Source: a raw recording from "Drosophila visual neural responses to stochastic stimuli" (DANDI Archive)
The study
The authors altered ion channel expression in single cell types of the fly's motion-detection circuit to ask how the timing of their signals relates to the speed tuning of motion detection. Tm3 is one of the excitatory inputs to T4, the direction-selective cells for moving light edges.

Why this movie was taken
It is one of many recordings, from control and manipulated flies, of neurons responding to visual stimuli; nobody chose it for what it shows. A living female fly has RNAi against the calcium channel cacophony in Tm3. Tm3 axons in the optic lobe express GCaMP6f (brighter when calcium rises), imaged by two-photon microscopy (930 nm). One grey panel. The clip covers 0 to 59.69 s in 195 frames, about 0.31 s apart, each averaging 4 raw frames, so faster changes are blurred. Times assume 13 Hz; the series header says 3 Hz, taken to be an error. It is an excerpt (raw frames 2535-3314 of 11577). What the fly saw during it is not stored. Horizontal stripes or uniform flicker are probably stray stimulus light; earlier motion correction can leave black margins and jumps. Contrast is fixed within this movie but differs between movies. Scale and orientation are unknown.

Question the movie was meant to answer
How does calcium in Tm3 axons behave over time during a visual-stimulus session when cacophony is targeted in these cells?

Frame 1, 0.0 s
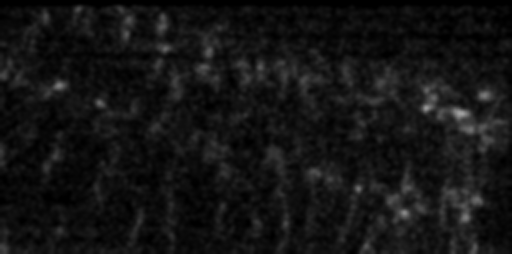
Tm3 neurons are columnar cells of the fly's optic lobe, repeated roughly once or more per point in visual space. From other work, each gathers input in the outer medulla, largely from the lamina cell L1, whose signal is inverted so that Tm3 depolarises when light increases. Its axon runs down through the medulla, releases acetylcholine onto T4 dendrites in layer M10, and continues to the lobula. Depolarisation opens voltage-gated calcium channels, including cacophony, the main presynaptic channel for transmitter release, so knocking it down could shrink or reshape the calcium signal passed to T4. How much channel remains is unknown here, and other calcium channels could still carry current.

The array looks mostly dim at this moment. Thin, roughly parallel neurites mark neighbouring columns, and they link or end near bands of small swellings that are probably synaptic arbors in different medulla layers, though the layers cannot be assigned without orientation. A few swellings, clustered in one group of neighbouring columns, are clearly brighter than the rest. They may hold more calcium, but stronger GCaMP6f expression or better focus would look the same, so only changes over time can separate activity from these static differences.

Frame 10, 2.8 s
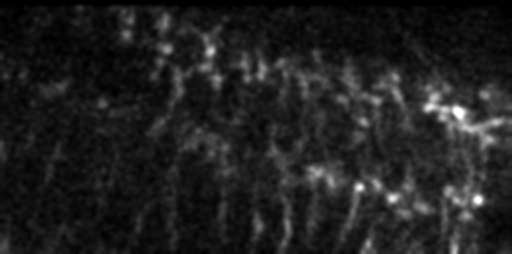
Tm3 axons across much of the array probably took up calcium together at the end of this interval. After staying fairly dim from 1.2 to 2.5 s, the swellings in both bands and the thin axons joining them brighten within about 0.3 s, while the space outside the neuropil stays dark, which argues against stray light. A weaker rise at 0.6 to 0.9 s lifted the background as well, so it is less trustworthy.

The brightest columns gain most light, but the mid-array arbors about double too, so in proportion the response is shared. The columns at the opposite end of the array stay faint. Neighbouring columns view neighbouring points in space, so a brightening covering part of the visual field could produce this pattern, but the stimulus is unknown. A small focus shift could also make axons appear sharper, and one frame cannot exclude it.

If the rise is calcium, these axons can still signal despite the cacophony RNAi, through remaining cacophony or other channels. Without a control, its size says nothing about the knockdown.

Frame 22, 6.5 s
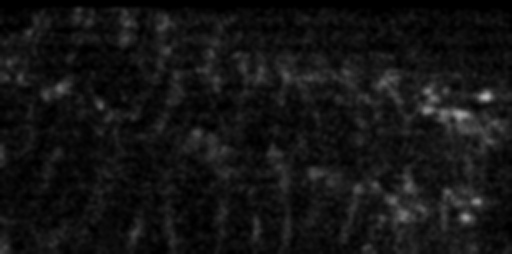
Tm3 axons held raised calcium for about 3 s, with fluctuations but no lasting decay, and then most of the array fell between 5.8 and 6.2 s and was low by 6.5 s. The strongest terminal, its branched neurite, the swellings in both bands and the axon shafts all lose about half their brightness. They stay in place: the branched neurite is still there at 6.5 s, only dimmer. GCaMP6f can fall within a few hundred milliseconds, so pumps clearing calcium once depolarisation eased could be this fast.

Not every process takes part. The isolated swelling beside the brightest terminal, a lower-band swelling and the arbors at the opposite end change little, so they stand out once their neighbours dim. They may belong to columns viewing another part of the scene, or to processes that respond weakly. A large shift in depth should have changed them too, which makes calcium the better explanation for the fall and supports the 2.8 s rise as calcium entry.

The smaller fluctuations during the plateau reverse within a frame or two and could include slight movement. What ended the drive is unknown, and the effect of cacophony RNAi cannot be judged.

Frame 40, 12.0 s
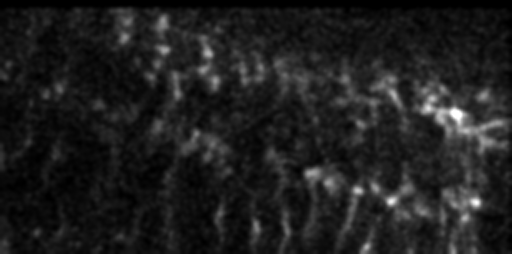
Tm3 axons probably took up calcium again from 11.1 s, after about 5 s at a low level with only modest fluctuations. The signal steps up by 11.4 s and keeps climbing to 12.0 s, so this rise is more gradual than the one at 2.8 s. The strongest terminal, its branched neurite, swellings in both bands and the axon shafts roughly double, in shapes already faintly recognisable during the quiet period.

The structures that changed little in the fall at 6.5 s change little now. The isolated swelling beside the terminal, one lower-band swelling and the arbors at the opposite end flicker at 11.4 s and then return close to their earlier level. Only some of the labelled processes therefore respond, and the same ones respond each time, as expected if a visual stimulus drives one group of columns. A change of depth or of illumination would hardly spare the same structures twice.

If so, enough calcium channel remains in these axons, cacophony or another type, to support a rise lasting seconds. Whether the knockdown has made it smaller or slower remains untested.

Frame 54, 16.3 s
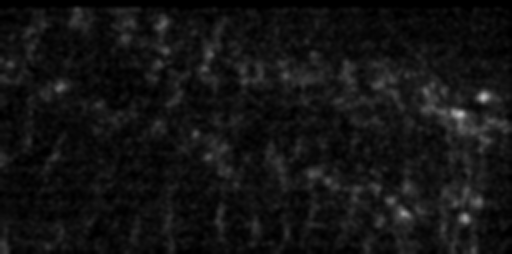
Tm3 axons kept their calcium raised for about 4 s, then cleared it: the array falls from 15.7 s, passes half its rise by 16.0 s and is low at 16.3 s. The branched neurite, strongest terminal, swellings in both bands and axon shafts dim in place, while the isolated swelling, one lower-band swelling and the opposite end stay close to their former level. The same set of processes fell at 6.5 s. Falling calcium in responsive axons explains this better than a shift in depth, which should not choose the same structures each time.

The brief peak at 14.2 s is less certain. Terminals and axons brighten and largely fade by 14.5 s, but the isolated swelling, part of the opposite end and the space outside the neuropil rise and fall with them. Stray light or slight movement therefore probably adds to that peak, although the responsive axons change more.

This fall comes about 10 s after the last. The multi-second rises suggest that these axons still signal with cacophony targeted, but not how well.

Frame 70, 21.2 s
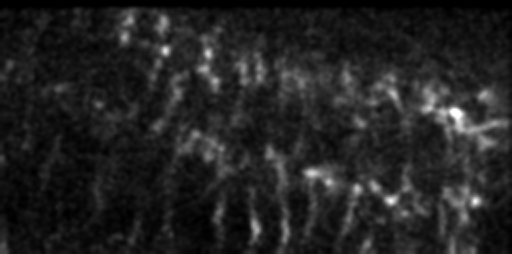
Tm3 axons stayed at low calcium until 20.6 s, with only small fluctuations, then rose sharply by 21.2 s, the third such rise. The strongest terminal, its branched neurite, swellings in both bands and axon shafts brighten together in place, most of the gain coming in one frame. The second lower-band swelling and the opposite end barely change, so the processes that respond are once more the same ones. The isolated swelling gains slightly, as a small amount of movement or scattered light could cause.

The timing adds something new: rises near 2.8, 11.4 and 21.2 s are 8.6 to 9.8 s apart, and the falls near 6.0 and 15.8 s are about 10 s apart. Such regularity is hard to get from random fly movement. A repeating visual stimulus that depolarises this group of columns for several seconds and then stops is the simplest explanation, though the stimulus record is missing. The effect of cacophony RNAi on these responses is not established.

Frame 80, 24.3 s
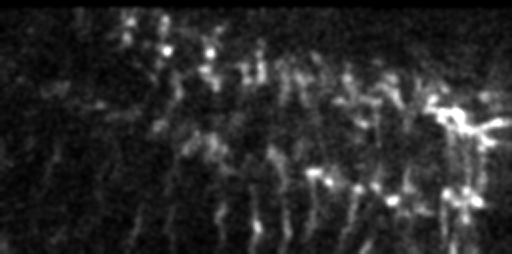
Tm3 axons probably took up more calcium by 24.3 s, on top of an already raised level. After the array dimmed to 22.8 s, two rises followed. At 23.4 s most columns brightened together, then partly fell back by 23.7 s. By 24.3 s the strongest terminal's side lobe, its branched neurite and the thin axons below had grown well beyond 23.4 s. Mid-array arbors and axon shafts gained as well, by about a fifth, while the upper arbors further toward the opposite end and one lower-band swelling merely held.

The isolated swelling beside that terminal hardly brightened between 23.4 and 24.3 s, so stray light is unlikely to explain the gain. The extra light is thus graded across the array, greatest in the brightest columns, as a moving or patterned stimulus reaching columns unequally could produce. That is a guess, and the terminal is near the top of the display range, so its own gain is understated.

The effect of cacophony RNAi remains untested.

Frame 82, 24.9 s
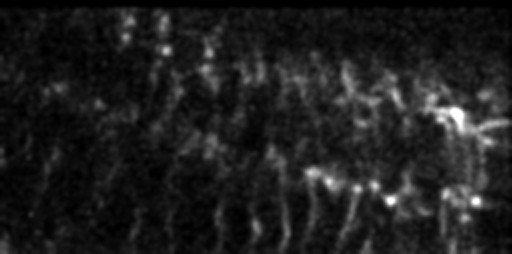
Calcium in the Tm3 axons of the brightest columns probably began clearing by 24.9 s, so the extra rise was brief. Most of the array dimmed first, by 24.6 s, while the strongest terminal and its branched neurite stayed bright. By 24.9 s the neurite, the terminal's side lobe and the thin axons below had faded too. Pumps removing calcium once depolarisation eased could act this fast, and a larger calcium load could make these columns appear to outlast the rest. The terminal is near the display's upper limit, however, so an earlier small fall there could be hidden.

The same structures remain in place, and the array stays far above its low level. The isolated swelling and a second lower-band swelling, which hardly follow the slow alternation, also dip at 24.9 s, so slight movement probably adds to the last step. The effect of cacophony RNAi on this decay cannot be judged without a control.

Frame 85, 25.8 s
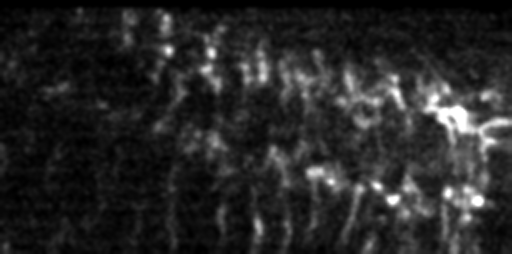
Tm3 axons in the brightest columns probably took up calcium again by 25.8 s, so the fall at 24.9 s was only a brief dip. The strongest terminal and its side lobe strengthened first, through 25.2 and 25.5 s, while much of the array changed little or unevenly. By 25.8 s the branched neurite, many arbors in the upper band and mid-array arbors had brightened too, bringing the array close to its 24.3 s level.

The early, local gain is the better evidence for calcium. The final step is shared by the isolated swelling and by a second lower-band swelling, which hardly follow the slow alternation, and the tissue has shifted slightly sideways by then, so movement probably adds to it. Faint striping at 25.8 s may be stray stimulus light, but it is too weak to explain the terminal's gain.

Calcium has now stayed raised for about 5 s, with dips that never approach the low level. The effect of cacophony RNAi remains untested.

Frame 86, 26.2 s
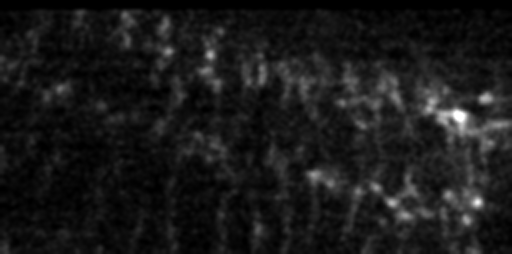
Tm3 axons across most of the array lost signal within one frame at 26.2 s, and calcium clearance after depolarisation eased probably explains most of it. The strongest terminal shrinks to a bright core, and its side lobe, the branched neurite, mid-array arbors and most lower-band swellings fade by roughly a third to a half. The isolated swelling, a second lower-band swelling and the opposite end keep roughly the level they had before 25.8 s, and no new structures replace the responsive ones.

The tissue also moves slightly during this frame, and the peak at 25.8 s was shared by processes that hardly follow the slow alternation, so part of the step is probably movement.

The falls now lie near 6.0, 15.8 and 26.0 s, close to 10 s apart, although the rises have been less regular. A stimulus that ends at fixed intervals would give this pattern, with the axons' onset depending on what appears in their part of the visual field. That is a guess. The effect of cacophony RNAi is untested.

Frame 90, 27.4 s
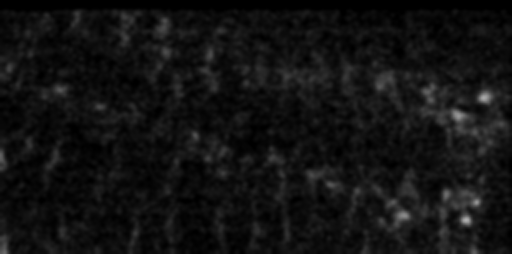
Calcium in the Tm3 axons probably cleared over about a second. From 26.2 to 27.4 s the strongest terminal fades step by step to its low level while keeping its general shape, losing about two-thirds of its remaining rise in the first 0.6 s. The branched neurite, upper-band arbors, lower-band swellings and axon shafts follow the same course. This smooth, shared loss suits pumps removing calcium after depolarisation eases, with the indicator's own off-rate included.

The isolated swelling, a second lower-band swelling and the arbors at the opposite end stay nearly level throughout, so fading illumination is unlikely. They are the same processes that hardly changed in the earlier falls, and they stand out now because their neighbours are dim. The neurite becomes faint by 27.4 s, but it fades gradually, so a shift in depth is not needed to explain its loss.

Whether cacophony RNAi alters this decay cannot be judged without a control.

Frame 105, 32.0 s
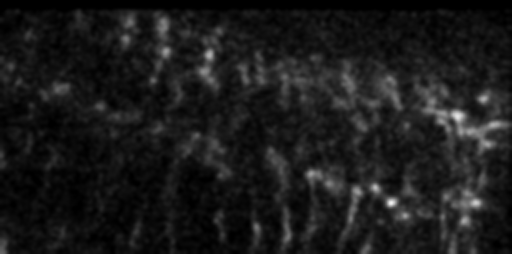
Tm3 axons in most columns probably took up calcium between 31.4 and 32.0 s, after about 4 s at a low level. The rise has a small beginning: by 30.5 to 31.1 s some lower-band swellings, axon shafts and upper arbors have brightened slightly, while the isolated swelling, the second lower-band swelling and the opposite end have not changed clearly. At 31.4 s nearly everything dims for a single frame, unresponsive structures included, as a brief movement would cause. The terminal, branched neurite, upper-band arbors, thin axons and lower-band swellings then brighten over two frames.

The isolated swelling and the second lower-band swelling only return to their level before that dip. The rise beyond it is therefore confined to processes that responded before, which fits calcium entry better than a change of depth. A weak early response followed by a stronger one could reflect a stimulus that reaches these columns gradually, but that is a guess.

This rise comes 10.8 s after the last. The effect of cacophony RNAi remains untested.

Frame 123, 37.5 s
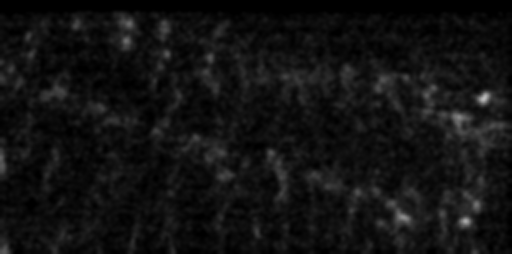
Calcium in the Tm3 axons probably stayed raised for about 4 s and then cleared within a second or so. The array reaches its high level at 32.6 s and fluctuates around it, with a deep but brief dip at 35.1 s. The isolated swelling and a second lower-band swelling share that dip, so movement or a change in detected light probably contributes. The strongest terminal and its side lobe are brightest at 35.7 to 36.0 s, when upper-band arbors are bright as well.

The fall comes at 36.3 s. Lower-band swellings, mid-array arbors and shafts drop first, while the terminal core stays strong to 36.6 s and then fades steadily to 37.5 s along with its neurite. The isolated swelling, the second lower-band swelling and the opposite end hold throughout, so the responsive axons lost calcium where they lay. The later fade of the terminal could reflect its larger calcium load.

This fall comes 10 s after the last, as the two before it did, which points to a drive with a fixed period. The effect of cacophony RNAi remains untested.

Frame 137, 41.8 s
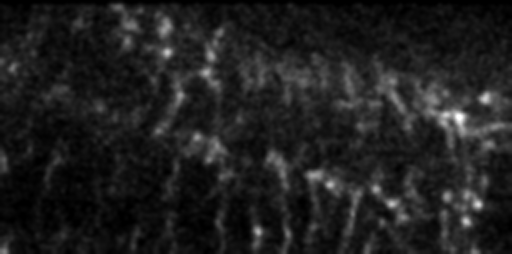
Tm3 axons across most columns probably took up calcium between 41.2 and 41.8 s, after about 4 s at a low level. A small rise at 40.6 to 40.9 s, strongest in lower-band swellings and axon shafts, may be its first part. At 41.2 s most of the array dims for one frame, including some structures that hardly follow the slow alternation. By 41.8 s the strongest terminal, upper-band arbors, thin axons and lower-band swellings have brightened well beyond the quiet level, while the opposite end changes little.

Movement is clearer here than at the earlier rises. The motion-correction margin shows the brain shifting from about 40.6 s, and the isolated swelling, usually steady, gains about 40 per cent at 41.8 s. Part of that frame's gain is therefore probably a change of position, but the isolated swelling falls back by 42.2 s while the responsive axons stay well above their low level. Calcium entry overlapping with a brain movement fits best.

This rise comes 9.8 s after the last. Its cause and the effect of cacophony RNAi remain unknown.

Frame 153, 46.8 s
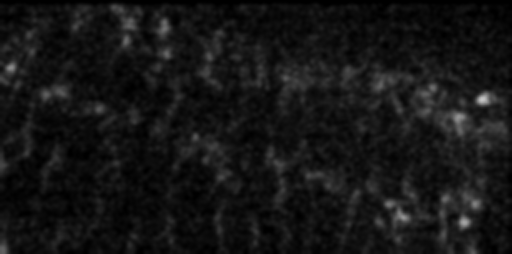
Calcium in the Tm3 axons probably stayed raised for about 4 s and then cleared from 45.8 s. The array passes half its fall by 46.2 s, about 10 s after the previous one, and is near its low level at 46.8 s. The strongest terminal, its branched neurite, upper-band arbors and responsive lower-band swellings lose more than half their brightness. The isolated swelling and the second lower-band swelling fade much less, and the structures that now stand out are ones that were present all along.

The peak just before it, at 45.2 to 45.5 s, is weaker evidence for calcium. Terminals and axons brighten, but so do the isolated swelling, the second lower-band swelling and the faint processes at the opposite end, none of which follow the slow rise and fall closely. Some change in detected light or in the depth imaged probably lifted everything, perhaps with calcium entry in the responsive axons.

The regular falls point to a stimulus that ends every 10 s. Whether cacophony RNAi shrinks the response remains untested.

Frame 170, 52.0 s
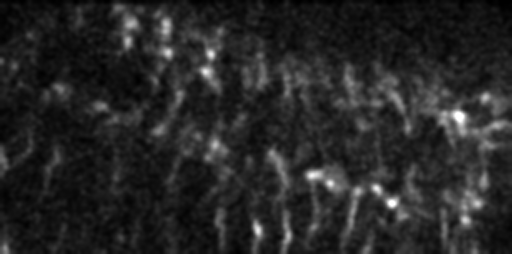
Tm3 axons across most columns probably took up calcium between 50.8 and 52.0 s, after about 4 s at a low level. The rise stutters: responsive lower-band swellings, axon shafts and arbors brighten at 50.8 s and 51.4 s and dim at 51.1 s and 51.7 s before the large step at 52.0 s. The tissue position is also unsteady over these frames, so the flicker may mix early calcium entry with movement.

At 52.0 s the terminal, its neurite, upper-band arbors, lower-band swellings and shafts all brighten in place. The isolated swelling gains, and the usually faint arbors at the opposite end nearly double for this moment, so the single frame overstates the response. Even at 50.8 s and 51.4 s, however, the responsive swellings stood above their quiet level while the opposite end did not, which favours calcium entry beneath the shared gain.

This rise comes 10.2 s after the last and extends the 10 s rhythm, as a repeating visual stimulus would. The effect of cacophony RNAi remains untested.

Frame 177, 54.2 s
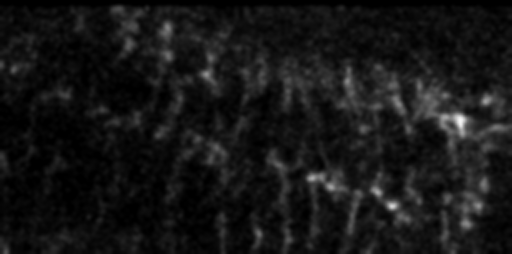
Calcium in the Tm3 axons probably stayed raised throughout this interval and grew in the brightest columns. After the onset at 52.0 s the array eased to 52.9 s but stayed well above its low level. At 53.2 and 53.5 s both bands brightened again, the terminal and its side lobe most of all, passing their 52.0 s level, while the arbors at the opposite end stayed dimmer than they were then. Those columns stayed bright at 53.8 s as some others eased.

The drop at 54.2 s is different in kind. The isolated swelling, the second lower-band swelling and the opposite end dim along with the responsive axons, so a brief movement or less detected light probably explains much of it, and it should not be read as pump-driven clearance alone. The slow response and the faster flicker on top of it therefore need not share a cause. Depolarisation that varies within one stimulus could also contribute, a guess. The effect of cacophony RNAi remains untested.

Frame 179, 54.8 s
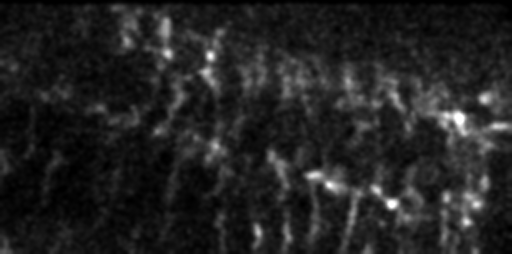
Tm3 axons returned by 54.8 s to about the level they had at 53.8 s, so their calcium probably stayed raised through the dip at 54.2 to 54.5 s. The strongest terminal, its branched neurite, swellings in both bands and axon shafts brighten in place, but so do the isolated swelling, by nearly half, and the arbors at the opposite end. Structures that do not follow the slow rise and fall thus took part in both the dip and the recovery.

That sharing makes movement or a change in detected light a better explanation for this step than a fresh burst of calcium entry, and the axons look slightly blurred at 54.5 s, as movement within a frame would make them. The responsive axons may also have gained some calcium, since a visual drive can vary within a few hundred milliseconds, but this frame cannot separate the two. The effect of cacophony RNAi remains untested.

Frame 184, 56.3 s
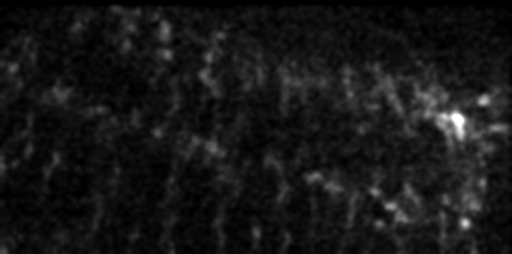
Calcium in the Tm3 terminal of the brightest column probably kept climbing after 54.8 s, before most of the array lost signal by 56.3 s. Through 55.4 s the array held roughly steady. By 55.7 and 56.0 s the terminal and its side lobe had expanded greatly, while mid-array arbors and lower-band swellings were beginning to fade. Prolonged local depolarisation, or a larger calcium load slower to clear, could explain this split. The isolated swelling also rises at 56.0 s, so part of the expansion may be movement.

The main drop takes one frame. The branched neurite, mid-array arbors and most lower-band swellings fade by a third or more, the isolated swelling falls only back to its usual level, and the opposite end does not change. The terminal still has a bright core, as it did at the start of the fall at 26.2 s, so calcium clearance there is not finished. The tissue shifts slightly in the same frame, which may add to the step.

This fall comes 10 s after the last, like those before it. The effect of cacophony RNAi remains untested.

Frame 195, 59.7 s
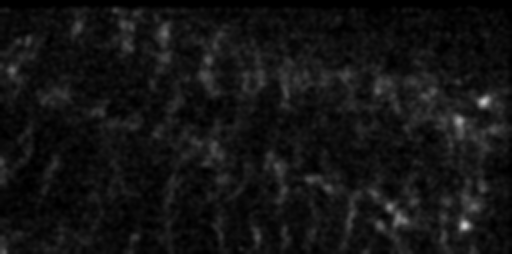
Tm3 axons finished clearing their calcium and stayed low to the end of the clip. The bright core of the strongest terminal falls sharply by 56.6 s and then more slowly to 58 s, while the isolated swelling beside it holds, which argues against fading illumination. At 56.9 s a lower-band swelling and a nearby axon shaft brighten as the terminal fades, then weaken by 57.5 s. The tissue is displaced in that frame, so this flicker is probably movement and not a new response.

Afterwards, lower-band swellings and shafts come and go slightly, as in earlier quiet periods, with no shared rise. On the 10 s rhythm the next rise would be due near 62 s, so this quiet fits it without testing it.

Across the clip, these axons probably take up calcium six times, for about 4 to 5 s each, despite the cacophony RNAi. The same processes respond each time and others stay nearly level, which movement alone would not produce. The missing stimulus record and control still leave the knockdown's effect open.

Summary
Tm3 neurons carry light-increment signals through columns of the medulla to T4. Depolarisation opens calcium channels, including cacophony, and calcium entry triggers transmitter release; pumps then clear the calcium. In this fly, the Tm3 axons alternated between low and raised calcium with a period of 10.0 s. Terminals, arbors and shafts across many columns rose near 2.8, 11.4, 21.2, 32.0, 41.8 and 52.0 s, roughly doubling, and began to fall close to 6, 16, 26, 36, 46 and 56 s. The falls are the more regular; the signal then took about a second to reach its low level.

Calcium explains this better than movement. The same structures are visible in both states, the responsive ones at about half brightness when low. A few processes, such as an isolated swelling beside the brightest terminal and the arbors at the opposite end of the array, change little with the rhythm. A slow drift in position, probably with some change of depth, runs through the clip, and faster flicker within the bright periods is partly shared by these steady structures. The axons ended low, with no clear trend in response size.

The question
Partly. With cacophony targeted, Tm3 axons still show repeated calcium rises held for about 4 to 5 s. The best evidence is this slow alternation itself. The rhythm is very probably the visual stimulus: five other recordings from the study, from one control fly, two other cacophony RNAi flies and two slowpoke RNAi flies, also repeat every 10.0 s. Faster peaks, such as those at 14.2, 45.2 and 54.8 s, are weaker evidence, because steady structures and sometimes the background brighten too.

The movie does not show whether the RNAi altered amplitude, timing or decay. The stimulus in each clip is not stored, the remaining channel is unmeasured, and one control fly cannot settle it. Averaging, and GCaMP6f itself, hide faster kinetics. Every interval rests on the assumed frame rate, though a period of exactly 10 s supports it.

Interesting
First, the three cacophony RNAi recordings hold their signal for seconds, whereas the control and slowpoke RNAi recordings show mostly briefer peaks, many of 1 s or less, within the same 10 s cycle. Slower calcium handling after losing cacophony could do this, but so could different stimuli or regions. Confidence is moderate for the difference between these clips, low for the cause. Aligning many control and RNAi flies to the same stimulus would test it.

Second, the array responds unevenly. The brightest columns gain most light, but in proportion the mid-array gains about as much, roughly twofold, while the opposite end barely responds. The extra brightness is therefore probably indicator level or resting calcium, whereas the silent end may view a part of the scene with no stimulus or respond poorly. Confidence is high for the pattern, low for the cause. Receptive-field mapping and tagged cacophony imaged in the same columns would help.

Third, the rises are less punctual than the falls, and some begin with a weak early step, as at 30.5, 40.6 and 50.8 s. A stimulus that varies from cycle to cycle but stops on time could explain this, or movement could blur the onsets. Confidence is moderate for the order, low for the cause. The stimulus record, behaviour and a calcium-insensitive second fluorophore would separate them.

